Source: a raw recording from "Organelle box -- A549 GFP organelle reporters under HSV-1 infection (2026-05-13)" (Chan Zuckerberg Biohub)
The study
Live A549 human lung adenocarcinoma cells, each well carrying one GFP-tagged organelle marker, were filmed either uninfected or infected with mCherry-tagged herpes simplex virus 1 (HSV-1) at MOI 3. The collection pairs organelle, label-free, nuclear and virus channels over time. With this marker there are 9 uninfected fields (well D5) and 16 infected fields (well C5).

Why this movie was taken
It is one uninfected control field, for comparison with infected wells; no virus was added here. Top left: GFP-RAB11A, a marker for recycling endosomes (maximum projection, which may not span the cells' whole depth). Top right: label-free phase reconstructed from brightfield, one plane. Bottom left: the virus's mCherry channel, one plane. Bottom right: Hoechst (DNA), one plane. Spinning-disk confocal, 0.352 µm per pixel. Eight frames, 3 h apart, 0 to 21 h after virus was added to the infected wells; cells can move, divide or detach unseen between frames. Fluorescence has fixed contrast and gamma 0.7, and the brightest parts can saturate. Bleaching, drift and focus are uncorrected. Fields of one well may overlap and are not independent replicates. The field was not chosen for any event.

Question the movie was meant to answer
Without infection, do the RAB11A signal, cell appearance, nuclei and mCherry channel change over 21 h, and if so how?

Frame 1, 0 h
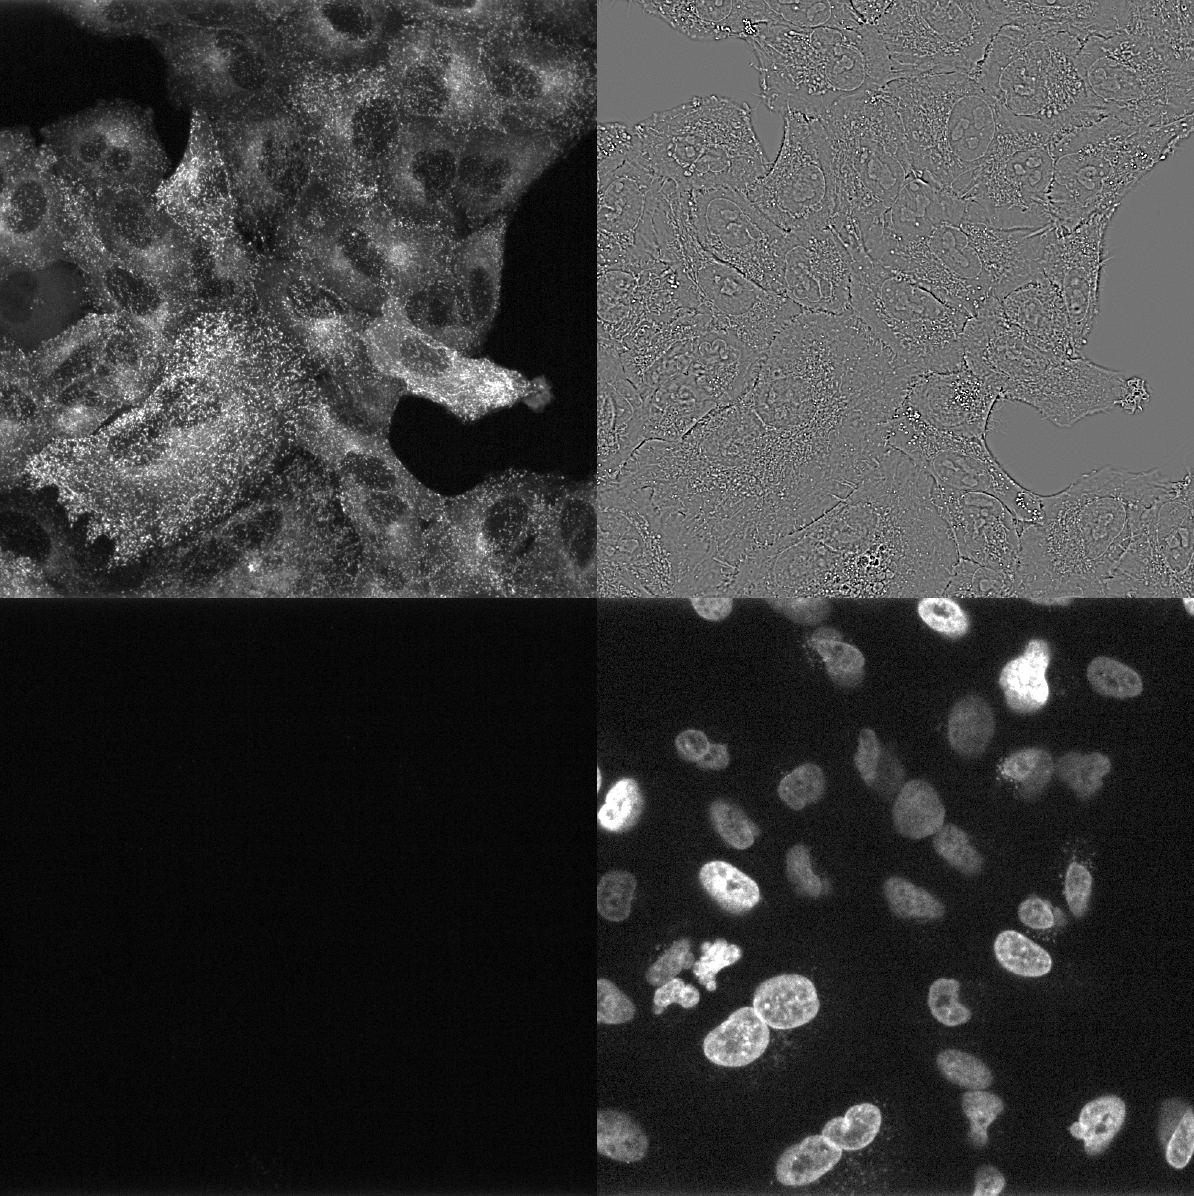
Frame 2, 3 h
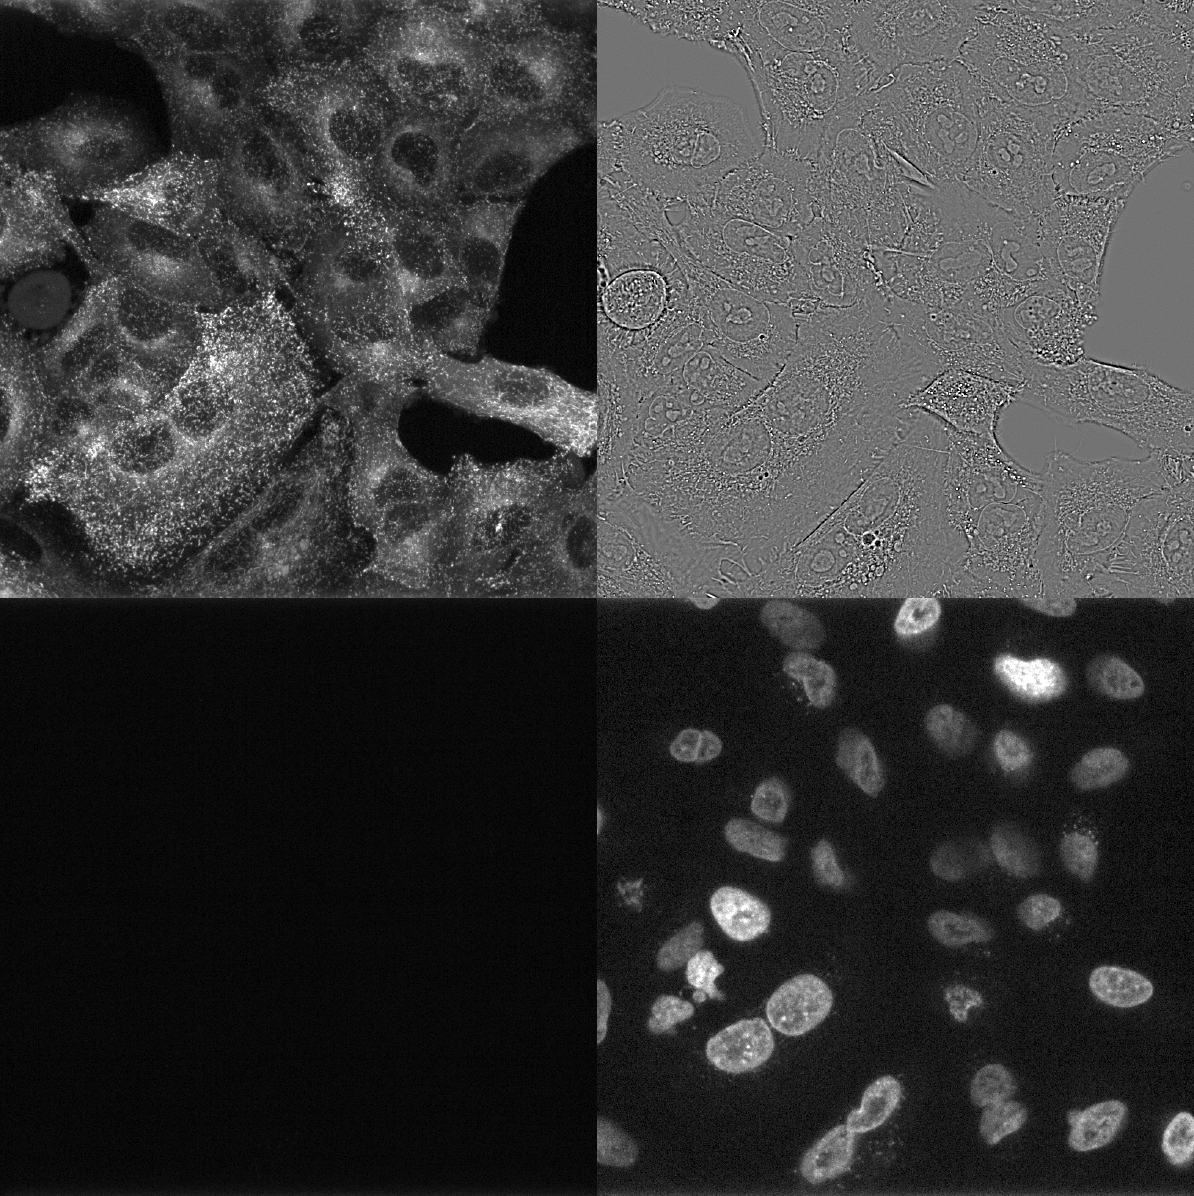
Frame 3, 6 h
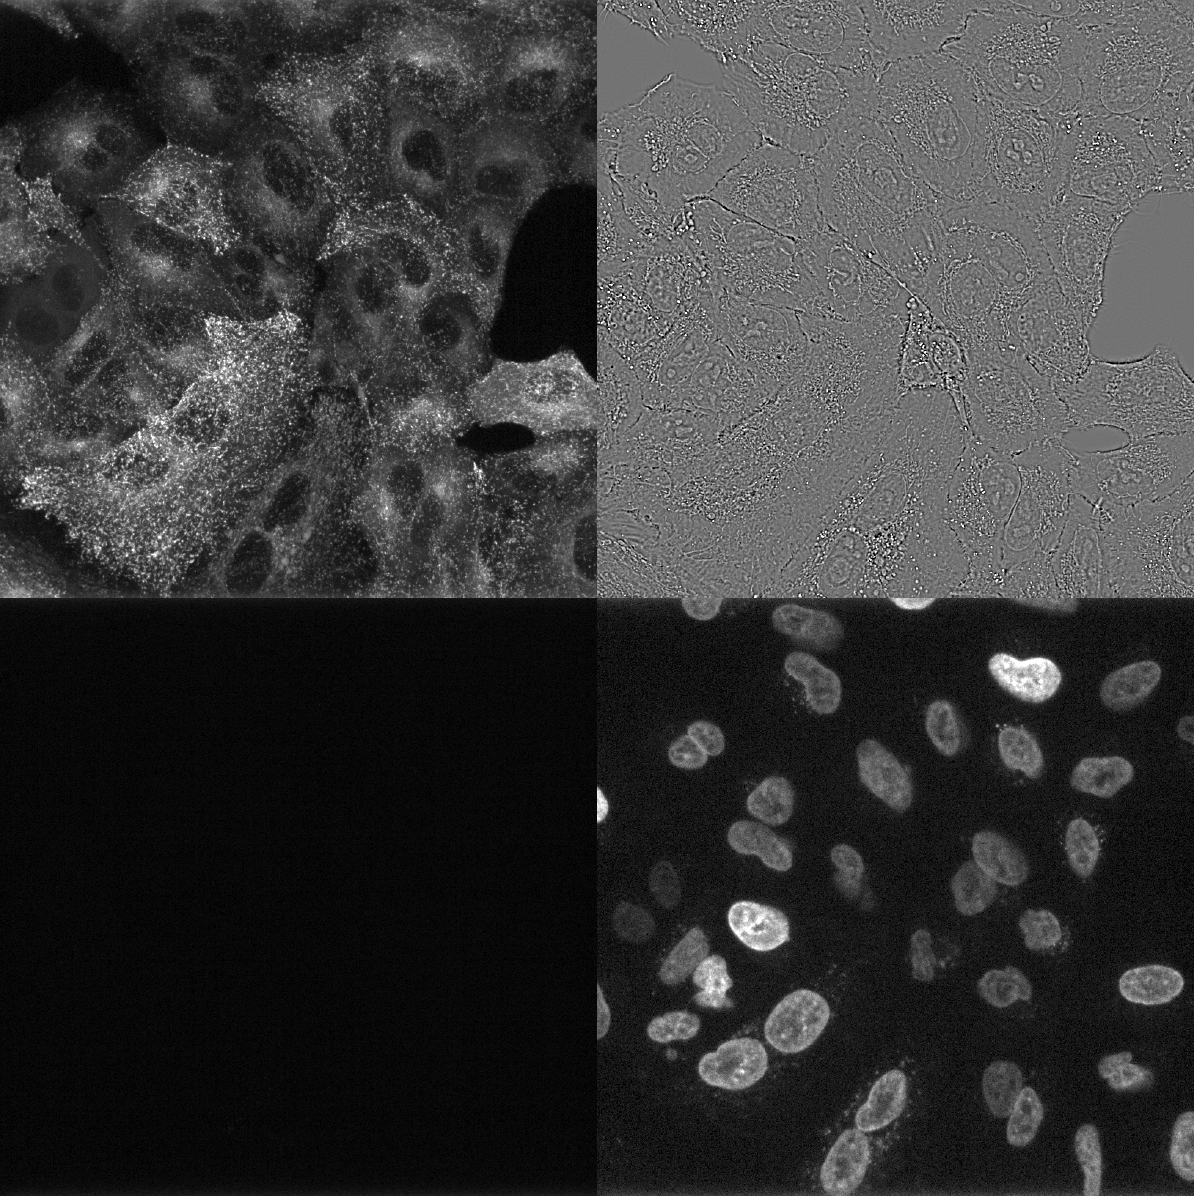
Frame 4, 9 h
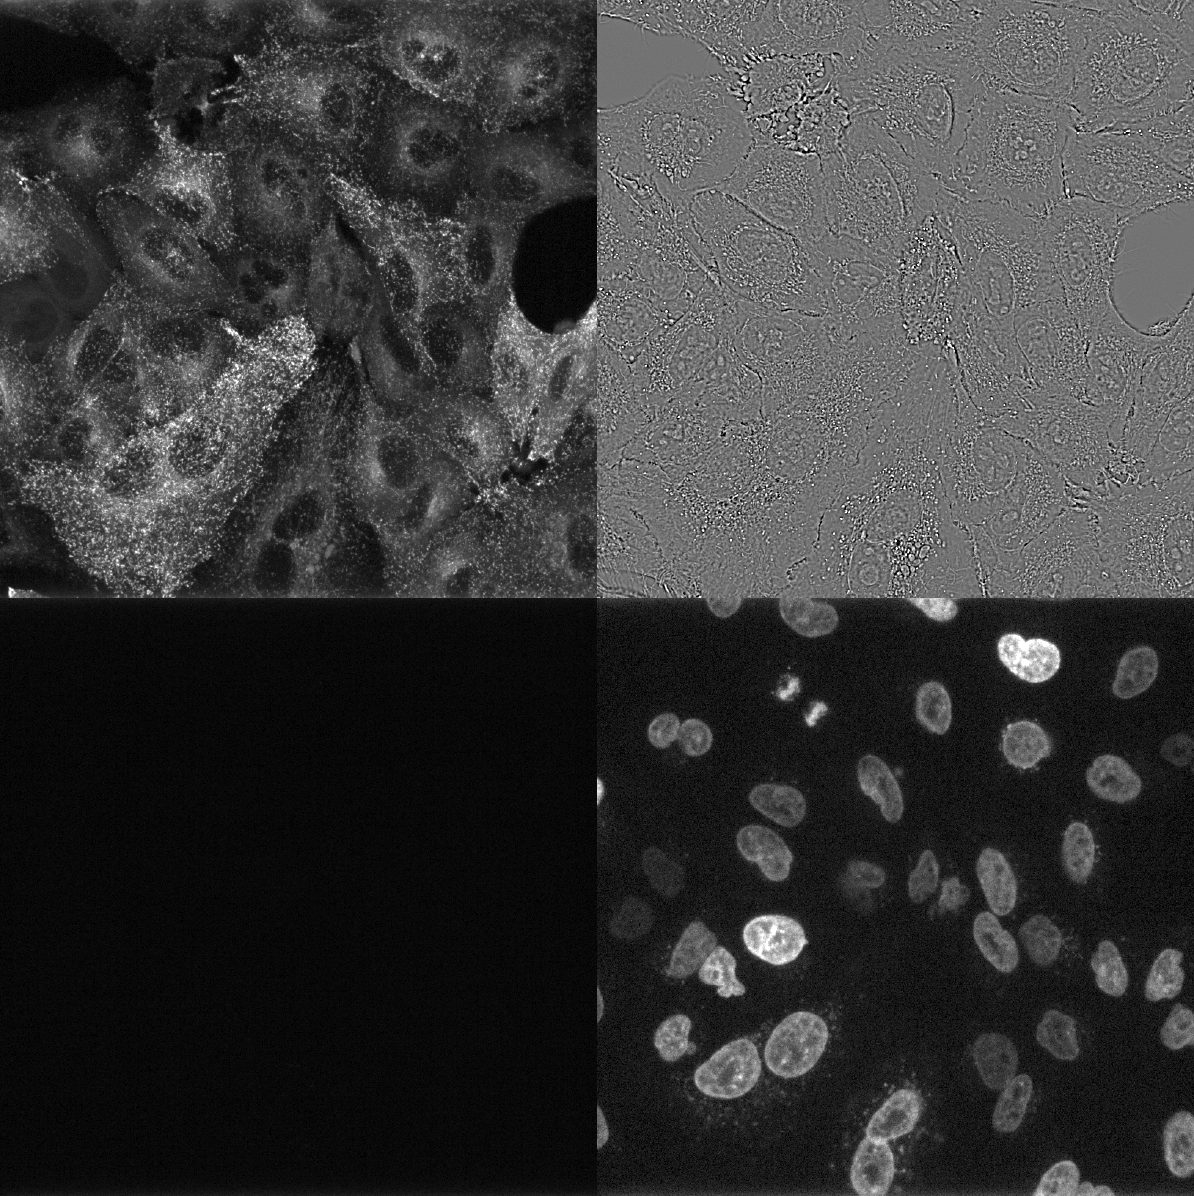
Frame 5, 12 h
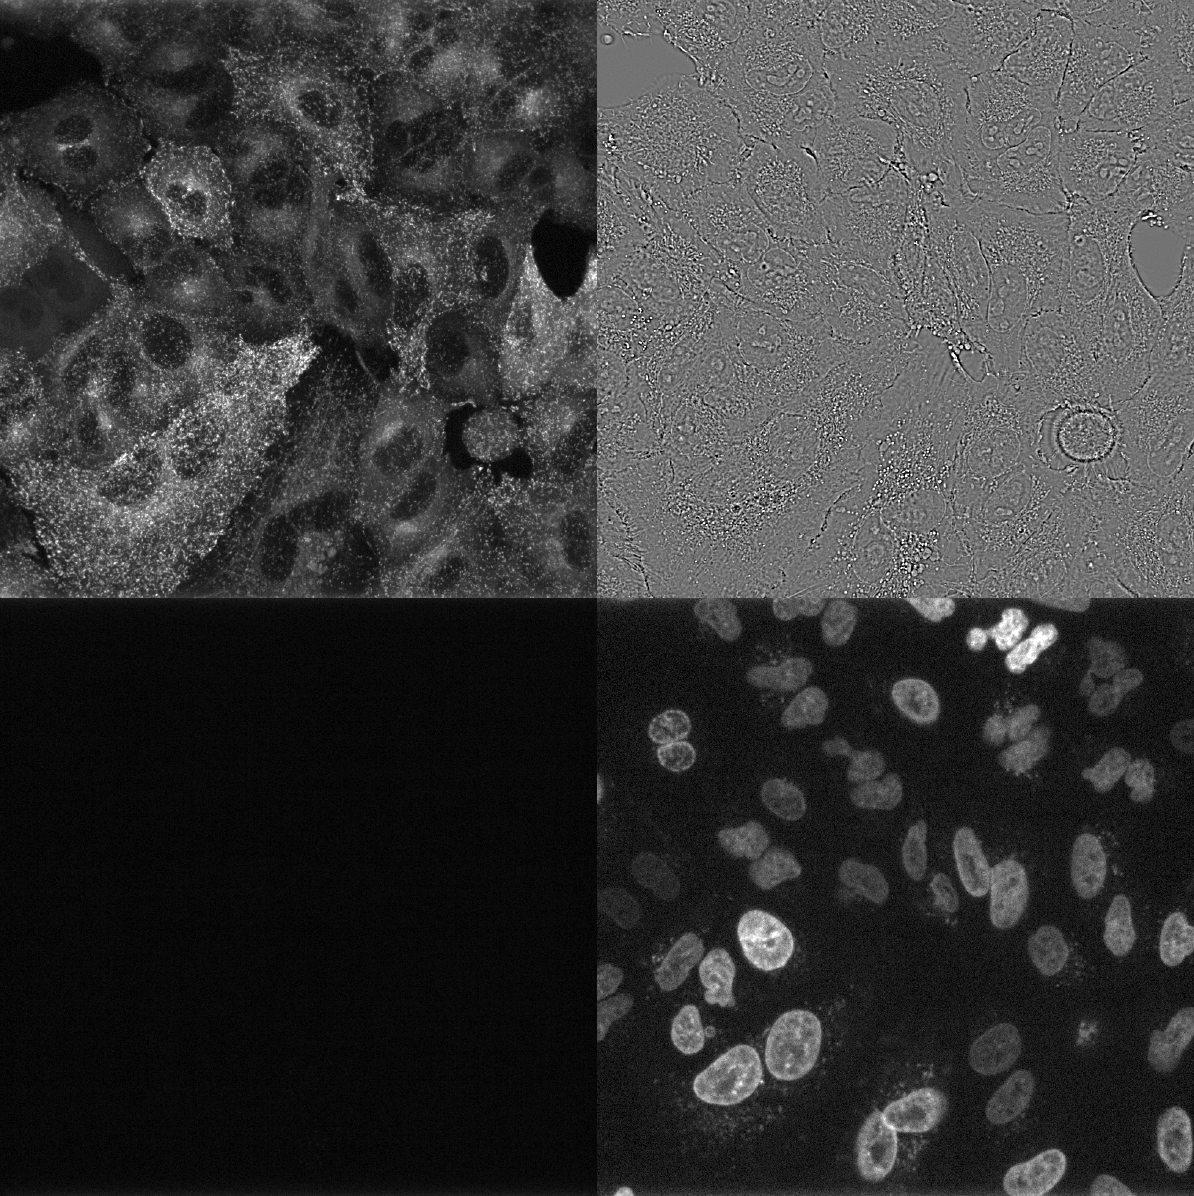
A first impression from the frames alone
A binucleate cell appears to take both nuclei into prophase together, with RAB11A gathered between them. Seen: two small touching nuclei persist from 0 to 9 h. At 12 h both show coarse, rimmed chromatin at the same time, nucleoli are lost in phase, and GFP-RAB11A forms a bar between the nuclei. At 15 h two irregular nuclei lie farther apart, each with its own RAB11A hub. Established: nuclei sharing one cytoplasm often enter mitosis together, and recycling endosomes gather near centrosomes. Inference: the cell made two mononucleate, probably tetraploid, daughters, with its recycling compartment pooled between the nuclei and then split. Mitosis itself falls between frames, so the nuclei could instead have separated without dividing, or the starting cells could be two tightly apposed cells.

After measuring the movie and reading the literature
Two-nucleus cell prepares both nuclei for division together
In one uninfected lung cancer cell with two nuclei, both nuclei showed coarse chromatin and lost their nucleoli in the same frame while the cell's recycling compartment formed a short bar between them, and three hours later two apparently separate cells stood in its place; division itself was not caught.

Not tested first: no frame shows metaphase, centrosomes and membrane are unlabelled, Hoechst is one plane, and no mononucleate prophase was found for comparison. The followed case is one cell.

Beside the upper-left gap of this uninfected field lies a spread A549 cell with two small touching nuclei. From 0 to 9 h one outline encloses both, with one RAB11A hub and no border between them. At 12 h both nuclei change together. Chromatin is rimmed and coarse, both above the 99th percentile for texture among 1,025 uninfected objects, although early frames of the same cell were already fairly textured. Nucleolar blobs in phase drop to roughly half and return at 15 h, while whole-field Hoechst sharpness is unchanged. This looks like prophase, and general defocus does not explain it.

In that frame RAB11A forms a band about 6 µm long between the nuclei, with the highest gap-to-surround ratio, 2.17, of 201 close pairs. The signal was already building at 9 h (1.67), and RAB11A concentration in the cell did not clearly increase. One interphase D_5_3 cell with visible nucleoli reaches 2.14, but as a diffuse hub. The maximum projection could make a groove look like a bar. The simplest reading is the usual pericentrosomal recycling compartment lying between the nuclei.

At 15 h two irregular nuclei hold the same territory with borders between them. Division is inferred, about 82% likely. Only one daughter has a clear RAB11A hub.

The first reader's 'probably tetraploid' daughters are not supported. The pair's summed Hoechst at 6 h (460) resembles one mononucleate neighbour that divides at 9 h (428), and the daughters (436) do not exceed that neighbour's (508). Under three thresholds the daughters lie at or below the median of the field. One plane cannot settle ploidy.

In D_5_4 one pair at 9 h looks very alike, rimmed nuclei with a compact bar (ratio 2.04), but its second nucleus is cut by the frame edge and its history is unclear. No such pair was found in D_5_1 or D_5_3, and infected pairs were not measured.

No paper accompanies the record. Binucleate cancer cells entering mitosis are established (PMC3208627); so are Golgi re-gathering at prophase centrosomes (PMC7290758) and recycling endosomes reaching the mitotic centrosome (PMC11321699). RAB11A between two prophase nuclei was not found in print, but is expected from these. One good case of an ordinary kind.

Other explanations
1. Nuclei separated without mitosis (about 0.08). For: no metaphase frame; only a moderate texture rise. Against: nucleoli vanish in both and return, nuclei change shape, a border appears.
2. Two apposed cells or unabscised sisters in step (about 0.08). For: sisters can be synchronous; no membrane marker. Against: one hub serves both nuclei, one outline, no border; two divisions should give four nuclei, and two are found.
3. The 12 h frame is early G1 after an unseen mitosis, RAB11A at the bridge (about 0.05). Against: same touching geometry as 9 h and area up (252 to 287 µm²), whereas the neighbour's anaphase shrank to 129-138 µm². Much stronger for the D_5_4 pair.
4. Focus, noise, saturation (below 0.03): flat field sharpness, no saturated pixels in the cell. Focus of this cell alone, if it rounded out of the single phase plane, could exaggerate nucleolar loss.
5. Bar is mainly a projection or crowding effect of endosomes in a groove between nuclei (about 0.25, compatible with mitosis). For: GFP is a maximum projection; gap ratios 2.14, 1.98 and 1.69 in one interphase D_5_3 cell with visible nucleoli. Against: that cell's signal is a diffuse hub, not a bar.

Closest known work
Nearest opened: PMC3208627 (passages): live imaging of cytochalasin-induced binucleate cells; 86-92% of HCT116, H1299, HeLa binucleates entered mitosis, bipolar or multipolar. Same: binucleate cancer cells divide. Differs: induced, no RAB11A.
PMC7290758 (opened): Golgi re-gathers at separated centrosomes before nuclear envelope breakdown in RPE1. Same: membrane compartment at centrosomes in prophase. Differs: Golgi, not reported for binucleates in the passages read.
PMC11321699 (opened): FIP5/occludin bring recycling endosomes to the centrosome; occludin there is most evident in prophase. Differs: mammary cells, not binucleates entering prophase.
PMC8933627 (opened): Rab11 endosomes at the centrosome before abscission; loss gives binucleate cells. Differs: mitotic exit.
PMC3310825 (opened): the Rab11 effector FIP3 is diffuse in metaphase and gathers over centrosomes in anaphase. Differs: FIP3, later stage.
PMC11287020 (abstract only): centrosome clustering and pseudo-bipolar mitosis after genome doubling.
Left as new: an image of RAB11A as a compact bar between two nuclei at apparent prophase, in one cell. Not found in searches 16, 17, 19-22, 27, 31, which cover titles and abstracts only.

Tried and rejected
Texture ranking including infected C_5_10 was swamped by virus-rimmed nuclei, so redone on uninfected fields. Went against the reading: RAB11A ring p98/median is only at the 92-95th percentile; top-5% share in a disc is 0.139 at 12 h against 0.121-0.155 earlier and max/median 5.51 against 7.28 at 6 h (the fixed disc includes neighbours), so total concentration did not clearly rise, only shape and place; the gap signal precedes the chromatin change; high gap ratios occur in interphase; 0-6 h texture overlaps in part with 12 h. The 0-3 h drift estimate was implausible and ignored. At 18 h the left daughter was edge-excluded from a check. No clear mononucleate prophase was found as a reference, so a binucleate-specific behaviour is untested.

